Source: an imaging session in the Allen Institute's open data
# When a running mouse stops: most somatostatin cells in visual cortex weaken, and a few switch on

This mouse ran for most of an hour, at about 40 cm/s, and kept interrupting itself with abrupt halts. Those halts exposed differences among the somatostatin (Sst) inhibitory neurons of its visual cortex. Of 60 cells, 55 formed a picture-driven majority, and most of these lost part of their response when the wheel stopped. One more answered mainly to a single picture. The other four, all in the higher visual area LM, went their own way. Three became active at nearly every halt, and one preferred running. Flashed pictures suppressed three of the four. Cells sharing one genetic label could therefore move in opposite directions at the same moment.

## The cells and the experiment

From other work, Sst cells are known to collect excitation from nearby pyramidal neurons and return inhibition, largely onto pyramidal dendrites. They and a second inhibitory class, the VIP cells, inhibit one another. In primary visual cortex (V1), Sst cells favour high contrast and VIP cells low contrast (Millman et al., 2020, eLife). Sst cells also grow more active as a stimulus becomes familiar (Hayden et al., 2021, Journal of Neuroscience).

The animal was a four-month-old male whose Sst cells made the calcium indicator GCaMP6f. A two-photon microscope followed 23 cells in V1, at depths of 145 and 225 µm, and 37 in the neighbouring lateromedial area (LM), at 150, 225 and 285 µm, about 11 times a second. One LM cell appeared at two depths and is counted once. Activity is given as a percentage of each cell's resting fluorescence.

The mouse had been trained to lick when a repeating picture changed, and had met these eight pictures in 27 earlier sessions. This was its first session of this passive kind, with the spout withdrawn and no reward. Pictures flashed for a quarter of a second every three quarters of a second. Over an hour the picture changed 351 times, and 174 flashes were omitted. Five minutes of grey screen came before and after, and ten showings of a 30-second film ended the session.

The mouse ran faster than 25 cm/s during 70% of the flashes and was still, meaning below 5 cm/s, during 15%. It made 222 abrupt stops, typically regaining speed about three seconds later. The stops did not look like drowsiness: the pupil widened at 85% of them, typically by 4%, and the eye often shifted. All measurements below come from this one session.

## Stopping weakens picture responses in both areas but excites cells in LM

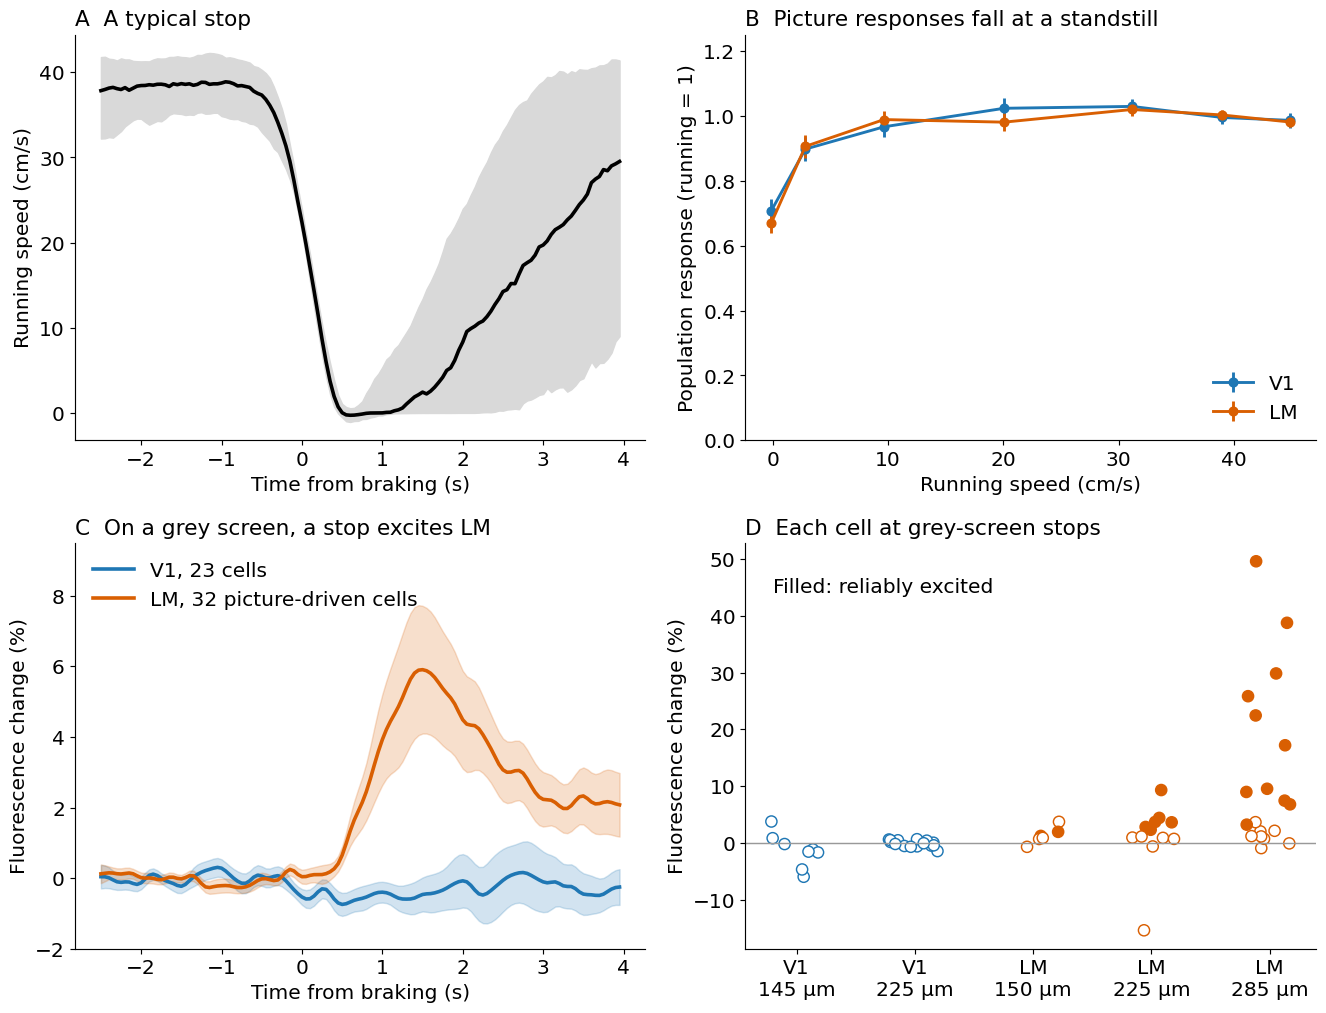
When the mouse was still, the typical picture-driven cell gave only 60% of its running response to its best picture. Responses fell in 48 of the 55 cells, about equally in V1 and LM. Speed itself hardly mattered. The population response was nearly flat from about 10 to 45 cm/s and dropped by about a third at a complete standstill (panel B). A wandering eye does not explain the loss, which was even deeper, down to 47%, when gaze stayed near its usual position.

Running is known to strengthen Sst responses during visual stimulation while doing little in darkness (Pakan et al., 2016, eLife). The probable reason is that Sst cells inherit the increased visual responses of the pyramidal cells that feed them. Here that increase behaved like a switch, almost fully on at a slow walk.

On the grey screen the two areas parted (panels C and D). The 25 stops made there excited 19 of the 37 LM cells and none of the 23 V1 cells. The effect was strongest at the deepest level, in 11 of 19 cells. Depth is not the whole explanation, since at 225 µm it appeared in 6 of 12 LM cells and none of 15 V1 cells. Fifteen of the excited cells were ordinary picture-driven ones, with small rises of typically 4%. During the pictures a stop lowered activity in five of those, while about as many still rose.

A stop may thus have two effects on an LM cell, adding some excitation while removing visual gain. The added excitation need not be a motor signal, however. In the picture-driven cells it grew with the size of the accompanying eye movement (rank correlation 0.49), and three stops with large eye movements supplied half of it. Without those three, only eight LM cells were still reliably excited. Many of the rest may have been seeing the edge of the monitor move across the retina.

## Four contrary cells follow movement, and the film silences one

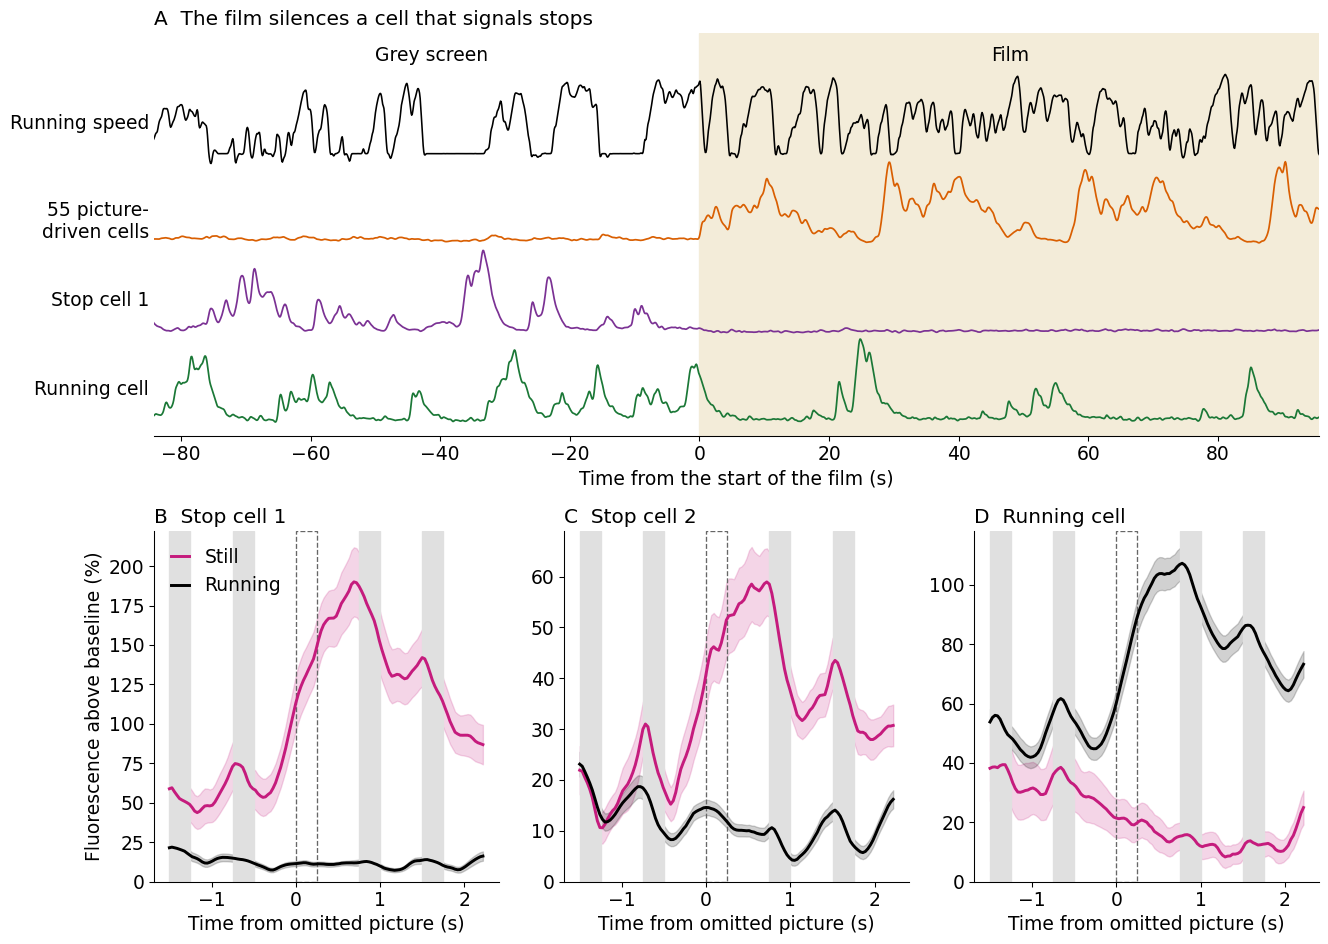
Five cells stood apart from the 55, with the weakest average picture responses and the most activity on the grey screen. One of them was a visual cell after all. A single picture raised it by about 30% at each flash, more than the typical cell's best response, and its apparent response to stops vanished when the eye held steady.

That leaves four contrary cells. One, at 225 µm, was a running cell, about three times as active during running as at rest, although which picture was showing mattered about as much. The other three, all at 285 µm, can be called stop cells. During the pictures each rose at 91 to 96% of stops, by 20 to 43% on average, and they responded at least as strongly on grey. They may be the extreme of a continuum, since a few picture-driven LM cells rose at about three quarters of these stops.

The stop cells kept different time. One, stop cell 2 in the figure, was halfway to its peak 0.24 seconds after the wheel slowed through 20 cm/s, before the mouse had come to rest. It then faded even if the mouse stayed still. The other two took 0.6 to 0.7 seconds and kept building through long pauses. The first marks braking, and the others report something closer to standing.

These signals survived the tests that cast doubt on the weaker ones. They persisted at stops with little eye movement, though the braking cell's was about halved. Pupil dilations during uninterrupted running did not reproduce them, nor did the few small eye movements made then. The surrounding tissue brightened only a tenth as much, and the image shifted by less than a pixel on average.

The most striking was stop cell 1, which no picture excited. While the mouse was still, it averaged 96% above baseline on grey and 81% during the flashes. During the film it averaged 5%, although the mouse went on stopping (panel A). Vision could shut off its movement signal almost completely, which also argues against a mechanical artefact of braking. This veto was not general: the third stop cell kept signalling stops during the film.

Omitted pictures revealed the same interplay (panels B to D; grey bars are pictures and the dashed box is the missing one). Most picture-driven cells simply fell quiet. Three contrary cells, which were normally pushed down by flashes, kept rising through the gap, and each did so mainly in its own behavioural state. With the mouse still, stop cell 1 reached 175% after an omission, against 82% after a picture. During running it reached only 11%. The running cell did the reverse, reaching 102% against 50% during running and showing no reliable effect at rest. Which cell announced a missing picture depended on what the mouse was doing.

The simplest mechanism is a movement-dependent drive that each picture interrupts through inhibition. An omission lets the drive run on, and no prediction of the picture is needed. Activity during omissions did overshoot the grey-screen level for the same state, so rebound or expectation may add something.

The identity of these cells is a guess. The running cell resembles VIP cells, which are suppressed by familiar pictures and ramp up through omissions (Garrett et al., 2020, eLife). The stop cells recall an Sst type marked by the gene Tac1, which is most active in stationary, synchronized states (Bugeon et al., 2022, Nature), although the widening pupil fits poorly with such a state. This mouse line also labels some fast-spiking parvalbumin cells (Hu et al., 2013, Frontiers in Neural Circuits), so a few cells may not be Sst cells at all.

## Most cells pool many pictures, but a few pick out one

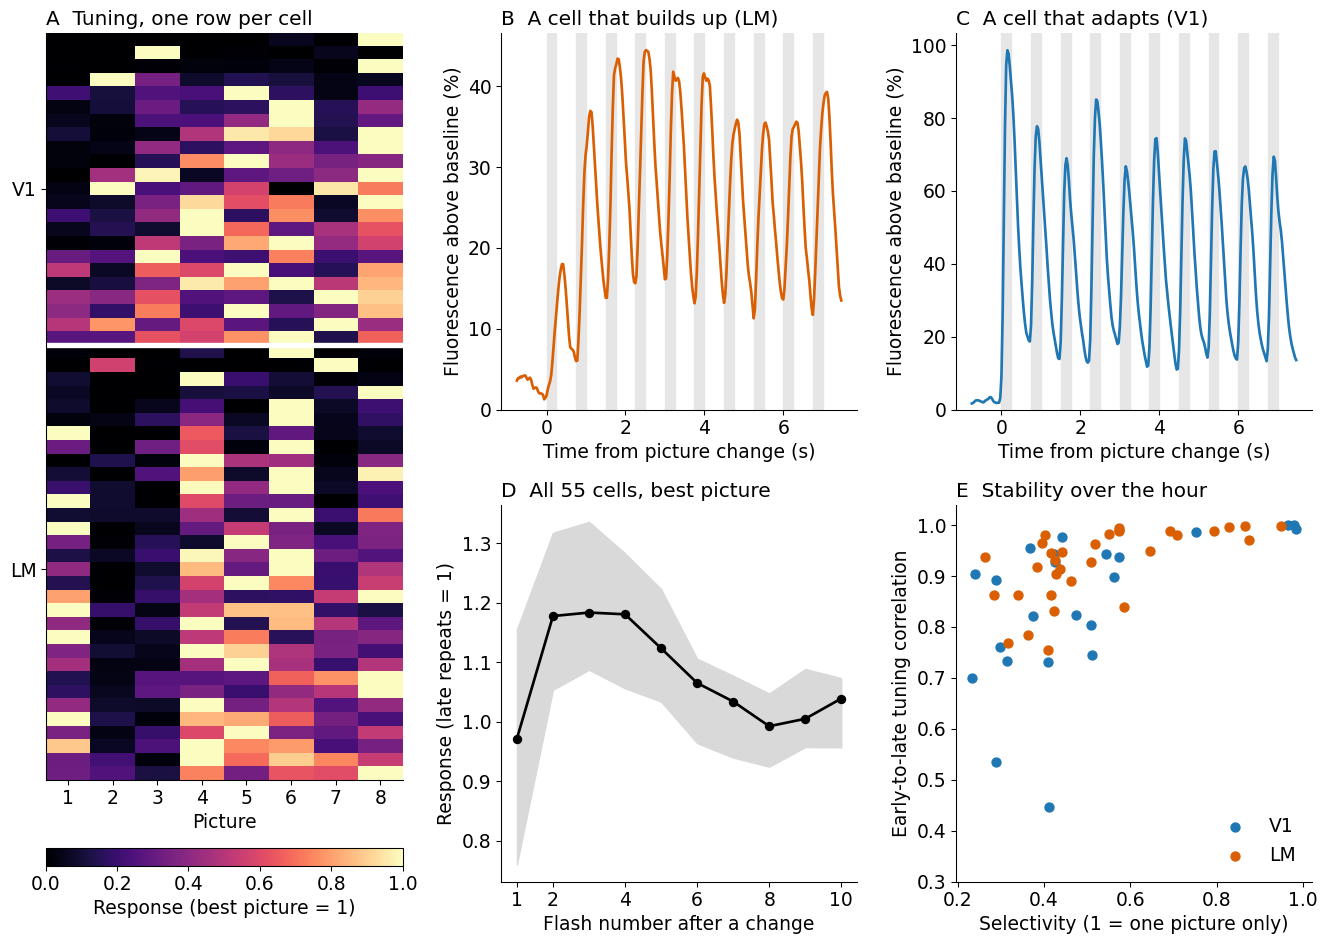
The picture-driven majority was broadly tuned, as expected of cells that pool many inputs. Fifty of the 55 responded detectably to at least five pictures. On a selectivity scale from 0, for equal responses to all, to 1, for a single picture, the median was 0.44. Yet nine cells exceeded 0.75. The three most selective lay at 145 µm in V1, where they made up three of only eight cells. Their second-best picture evoked no more than about a tenth of their best response. The surrounding tissue was much less selective, so it cannot have lent them this tuning.

Responses typically reached half their height about 135 ms after picture onset. The two extremes were both among those three V1 specialists, and they preferred the same picture. One took about 65 ms. The other took about 285 ms, by which time the picture had gone. The slow cell may respond to the picture's disappearance, or may need prolonged input to reach threshold.

Neighbours shared biases (panel A). Picture 3 drove V1 cells to 42% of their best response on average, but LM cells to only 10%. Picture 1 did the opposite, at 14% and 40%. The biases held at every depth. They probably reflect which part of the screen each patch of cortex viewed, more than any specialization of the areas.

Together the 60 cells identified the picture on 98% of single flashes held out for testing, where chance is 12.5%. Accuracy was 99.5% during running and 88% at rest. Without the nine specialists and the five cells that stood apart it was still 92%. Inhibition from this population therefore probably has a different pattern for each picture. The specialists may draw on a few similarly tuned pyramidal cells, or may need so much input that only one picture suffices.

No cell was indifferent to everything shown, since even stop cell 1 was suppressed by it. Cells are found by their activity in such recordings, however, so silent ones could have been missed.

## A new picture recruits most cells fully only on its second flash

A change of picture was the event this mouse had been trained to report, and its behaviour still registered it. It slowed by 3.2 cm/s on average after a change, more for some pictures than others, and not at all after an omission. Its chance of stopping within a second and a half doubled, from 9% to 18%.

Most Sst cells did not give that event their largest response. Allowing for calcium left over from the previous flash, the first response to a cell's best picture was typically 79% of the second, and it was smaller in 47 of 55 cells. Responses stayed high through the fourth flash, then eased by 16% from the eighth onward (panel D, where shading spans the middle half of cells). The slowing of the mouse was not the cause, because the ratio was 77% during fast running alone. Other ways of treating leftover calcium put the first response anywhere from 70% to over 90% of the second.

A change thus brought a delayed boost, with no dip before it. Averaged over all pictures, the population answered the first flash 14% more strongly than the last flash of the old picture, and the second about 30% more strongly.

With the allowance for leftover calcium, about half the cells built up reliably, and the most extreme began at only 38% of its response to the next three flashes (panel B). Few did the opposite. The three superficial V1 specialists leaned that way, with first responses 20 to 40% above the next three (panel C shows the strongest).

The build-up depended on a cell's recent activity. In 36 cells that allowed the comparison, the first response was 69% of the second when the old picture had driven the cell weakly, and 89% when it had driven it well. Cells with weak first responses also tended to respond weakly after the longer gap of an omission. Pyramidal synapses onto Sst cells are known to strengthen with repeated use, and Sst cells include both sensitizing and depressing kinds (Heintz et al., 2022, Nature Communications). Such strengthening could explain the build-up if it lasts through the half-second gap. So could the indicator, which brightens more steeply when calcium is already raised.

## Strength settles within minutes while preferences hold

Despite weeks of familiarity, the pictures began with a surge. In the first two minutes, responses during running were about 1.5 times their later level in V1 and 1.4 times in LM. They settled within five to ten minutes and then stayed level, even though the pupil widened by about a third over the hour. This early decline probably reflects adaptation to the flashing sequence, a separate process from the growth of Sst responses over days reported elsewhere.

Preferences changed little. Tuning in the first and last quarter-hours had a median correlation of 0.93, compared with 0.99 for samples interleaved in time. Forty of 55 cells kept the same best picture, including all nine specialists (panel E). Those that switched mostly had two nearly equal favourites. The population pattern from the first quarter-hour still identified 94% of flashes in the last. Some individual cells did strengthen or weaken, but these changes tracked their resting brightness, so slow drift of focus may account for part of them.

## The film drives the majority hardest, and a few cells fill its lull

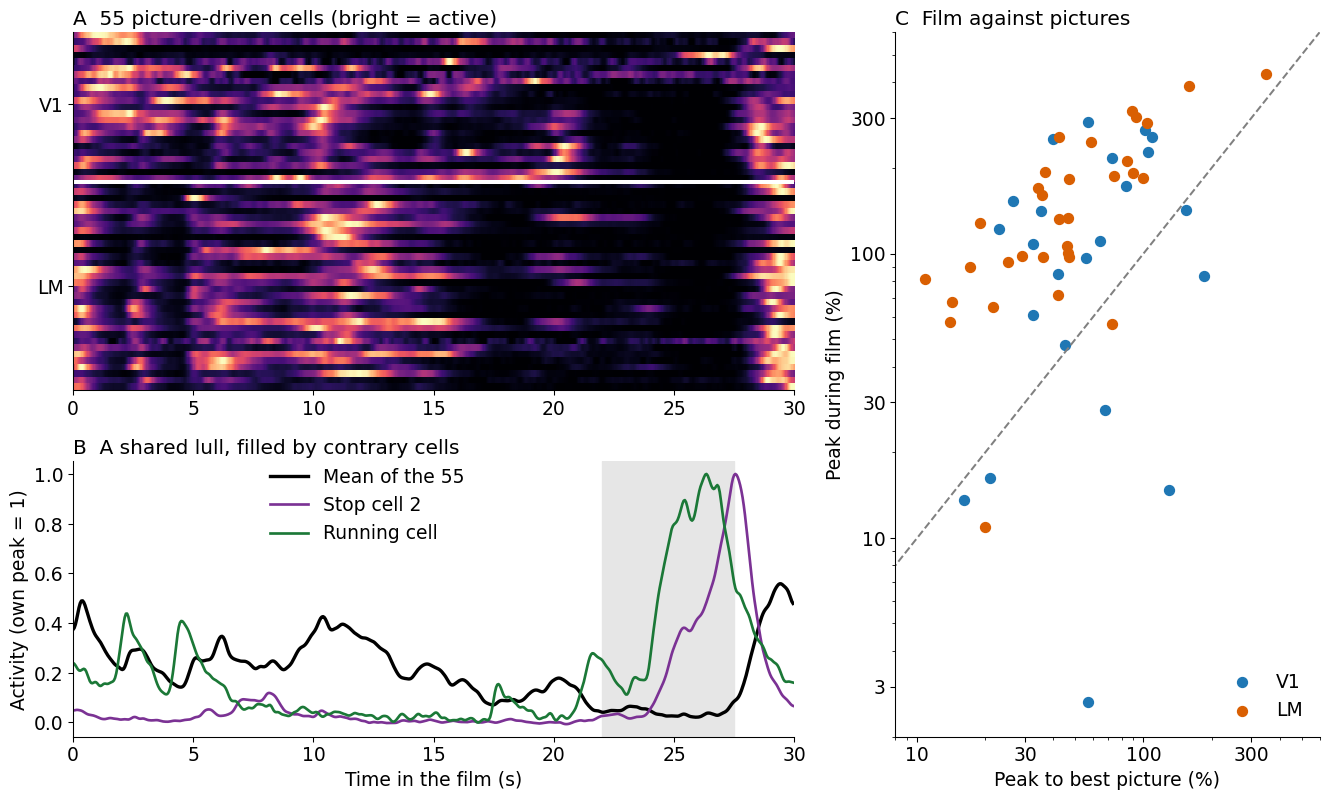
The trained pictures used only part of these cells' range. In 46 of 55 cells the film evoked a higher peak than the best picture, typically 2.7 times as high (panel C). Average activity in the typical cell was 3% on grey, 10% during the pictures and 25% during the film. Film responses were highly repeatable, with a median correlation of 0.95 between averages of alternate showings. Continuous, moving input probably sustains the pyramidal firing that recruits Sst cells. It also gives calcium longer to accumulate: for the steepest rise within 0.3 seconds, the film's advantage was only 1.5 to 2 times.

There were sharp exceptions. Two selective V1 cells that still answered their favourite pictures at the end of the hour reached only 5% and 11% of those peaks in the film. Judged by the film alone, they would have seemed nearly unresponsive.

Both areas shared a lull, from about 22 to 27.5 seconds into the film. The typical cell fell to 2% above baseline, against 30% during the rest of the film. The lull appeared in all ten showings, with little difference in running speed. It ended in a burst, and 22 cells reached their peak in the last two seconds.

Three of the four contrary cells peaked during the lull or at its very end (two appear in panel B). A tempting explanation is that they receive inhibition that rises and falls with the picture-driven population. That fits the running cell, which returned to roughly its grey-screen activity. It is not enough for stop cell 2, which burst in every showing, whether or not the mouse stopped, and reached about 260%. That is far above anything it did on grey, when the majority was about as quiet, so the scene probably excited it. The slow V1 specialist also peaked in the lull, while stop cell 1 stayed silent.

The session leaves open the wiring behind these differences. It does show that an average over all Sst cells would have hidden a few LM cells that rise at the halts and gaps where the rest weaken.

